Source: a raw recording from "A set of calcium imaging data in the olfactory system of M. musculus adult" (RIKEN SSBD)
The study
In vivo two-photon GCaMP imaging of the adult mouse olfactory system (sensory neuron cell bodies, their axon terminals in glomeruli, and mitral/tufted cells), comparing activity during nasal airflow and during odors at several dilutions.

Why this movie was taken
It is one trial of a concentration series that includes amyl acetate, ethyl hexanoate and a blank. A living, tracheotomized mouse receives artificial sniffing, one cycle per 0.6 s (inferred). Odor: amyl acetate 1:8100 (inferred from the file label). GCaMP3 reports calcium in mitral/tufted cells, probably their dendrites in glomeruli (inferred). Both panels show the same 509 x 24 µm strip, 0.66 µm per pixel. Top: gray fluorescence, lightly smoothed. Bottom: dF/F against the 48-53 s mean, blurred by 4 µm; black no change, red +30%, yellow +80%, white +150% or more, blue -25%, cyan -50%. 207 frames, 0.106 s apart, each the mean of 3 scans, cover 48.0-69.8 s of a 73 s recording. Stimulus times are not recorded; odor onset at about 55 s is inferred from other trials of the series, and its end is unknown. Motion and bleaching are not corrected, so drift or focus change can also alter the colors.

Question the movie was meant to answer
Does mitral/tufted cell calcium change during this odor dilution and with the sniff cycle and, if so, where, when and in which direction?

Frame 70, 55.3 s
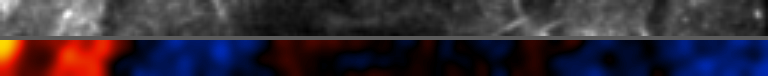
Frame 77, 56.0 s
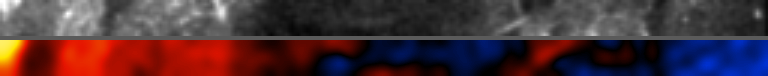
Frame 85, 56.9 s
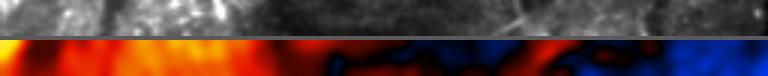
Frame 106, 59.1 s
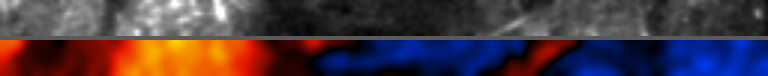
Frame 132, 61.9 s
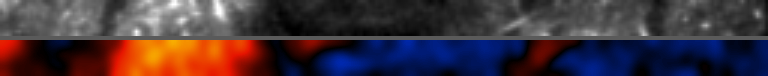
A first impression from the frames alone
Odor abolishes the sniff rhythm of non-responding glomeruli, not just their mean level. Calcium in the far end falls to about 13-15% below baseline, the patch beside the strands goes to about 9-13% low, and both lose nearly all of their 0.6 s beat until about 61-62 s. The beat then returns. In the blank both keep their rhythm. Loss of the beat, and its recovery while the dim stretch stays low, argue against bleaching or uniform drift alone. Inference: the odor removes the airflow-driven background in glomeruli it does not excite, which would sharpen contrast between responding and silent channels. Lateral inhibition and reduced sensory drive both remain possible.

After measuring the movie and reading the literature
Odor silences the sniff beat in unexcited glomeruli
In one mouse, two patches of the smell map lost 83-96% of their sniff-by-sniff calcium beat in all seven cases where an odor did not excite them, and kept most of it in the single no-odor trial; the cause is untested.

First, what is missing or failed. No nasal-flow record, z reference, sensory-terminal image or drug block is available, so cause is untested. A stricter test of my earlier claim that dimming and beat loss are one event failed in the far patch: pre-odor cycles alone correlate weakly (r 0.04-0.54) and do not predict the odor floor.

What is seen is strong. Artificial sniffing makes mitral/tufted glomeruli brighten slightly each cycle. In the main movie the far beat falls from 5.6 to 0.85% dF/F and returns to 5.8%; the patch beside the strands goes from 4.9 to 0.8 to 7.2%. Across movies, 7 of 7 patch-trials that the odor did not excite keep only 4-17% of their beat. The blank keeps 72% and 83%. Odor windows lie below all 45 baseline windows, the gray panel agrees, and the beat has not moved to another frequency.

Averaging three scans samples the beat nearly six times per cycle, so it cannot erase it here, and the same averaging preserves strong beats in excited patches. The 4 µm blur mixes neighbors but cannot make a time-locked loss; the gray panel has no baseline division. Low clipping is absent. The excerpt omits the first 48 s.

The pattern depends on odor. Ethyl hexanoate excites the beside patch, while the large glomerulus excited by amyl acetate then loses two thirds of its beat. Lateral shifts are tiny. Against me, fine contrast falls 17-35% in all seven cases and not in the blank, so a small focus change remains possible, although silencing of active structures gives the same sign.

Other evidence narrows the claim. Other unexcited areas lose only part of their beat. The strands lose beat while brightening. One beside trial starts falling before clear odor onset. The blank excites the leftmost patch and trims the far beat, so it is not inert. Not every excited patch beats harder. Recovery can be slow.

The reader's loss of rhythm is therefore confirmed for these two patches. 'Not just their mean level' remains undecided: whole-trial correlations and the blank's extrapolation to -14% favor one shared cause, while pre-odor cycles and the strands do not. Removal of an airflow-driven background is a reasonable inference. Sharper contrast is untested.

The nearest paper I opened, PMC8059884, found suppressed mitral/tufted calcium usually alongside reduced glutamate, so weaker excitatory drive is a serious alternative to lateral inhibition. Odor suppression of ongoing activity at 2 Hz artificial inhalation is already cited in a check. What is left is the near-complete loss of the beat, in one mouse. The probable source paper could not be read and may plot it.

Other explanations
1. Axial movement or focus change, about 8% (raised from 4%). For: relative fine contrast in these patches falls 17-35% during odor in 7 of 7 patch-trials and recovers, but not in the blank; right-side image correlation falls from 0.91-0.95 to 0.78-0.90. Against: landmarks stay in place (correlation 0.79-0.92), mean right-side lateral shift is at most 0.05 µm during odor, and the beside patch's change reverses with odor. Loss of signal from active structures would give the same contrast change. No z-stack or reference channel exists, so it cannot be excluded directly.
2. Bleaching or drift, under 1%: reversible, absent in blank.
3. Detector coupling to bright glomeruli, about 1%: in amyl acetate 1:100, the beat fails at about 55.6 s while total light at 55.6-56.8 s is below baseline (0.148 versus 0.161).
4. Saturation or tonic high calcium, under 2%: patches dim, and no pixel in the 7 cases is clipped low.
5. Flow or pump change with odor delivery, about 5%. For: flow is not recorded, and the blank itself excites the leftmost patch and cuts the far beat to 0.72. Against: excited patches keep beating.
6. Within neural suppression, weaker sensory drive versus circuit inhibition is open, roughly 40:60 by judgment only.
7. Out-of-focus neuropil contributes: the dark gap and dim middle also beat.

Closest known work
Nearest opened: PMC8059884 (passages), glutamate and calcium imaging in mitral/tufted tufts; suppressive calcium responses nearly always came with reduced glutamate. Same: odor suppression in glomeruli. Left as possibly new: near-total loss of the ongoing sniff beat in unexcited patches, in 7 of 7 patch-trials; I saw no such measure in the passages read.
PMC6597857 (passages opened): cites that about a third of mitral/tufted cells show odor-evoked suppression of ongoing activity, more prevalent at 2 Hz artificial inhalation (Economo 2016). Different: slow inhalation, mostly rare suppression.
PMC6474342 (Economo 2016): not in the open collection; known only by citation and probably closer.
PMC11908152 (passages opened): stronger excitation drives more suppression in subsets of glomeruli; beat not seen in passages read.
PMC3027679 and PMC3432043 (passages opened): airflow alone drives respiration-locked firing in rat; odor changes the pattern in single cells.
PMC7335155 (passages opened): antagonism at sensory neurons, citing Inagaki 2020; supports the sensory rival.

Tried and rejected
Frequency shift or jitter of the beat: rejected. Lateral motion: rejected; axial motion is not excluded. My claim that the dimming is mostly what lost beats would leave: withdrawn as a firm claim, because pre-odor cycles do not support it for far. Dimming as a requirement for beat loss: against it, the strands lose beat (0.28-0.62) while their mean rises 1.0-17.4% in 4 odor trials; contamination or movement there was not separated. 'Excited patches beat harder' is not general: x60-105 does not (0.84-1.02). The first-reader point that the beat recovers while a dim stretch stays low is not independent evidence for far, whose mean recovers with its beat. Recovery is slow and incomplete in some trials: far 2.9-4.6 after amyl acetate 1:100, from 5.26. Beside baseline in the main movie was not steady (split ratio median 1.54). Also seen: after amyl acetate ends, the large excited glomerulus stays at 0.5-2.5 from 6.9-7.3 for about 6 s in 3 of 3 trials.

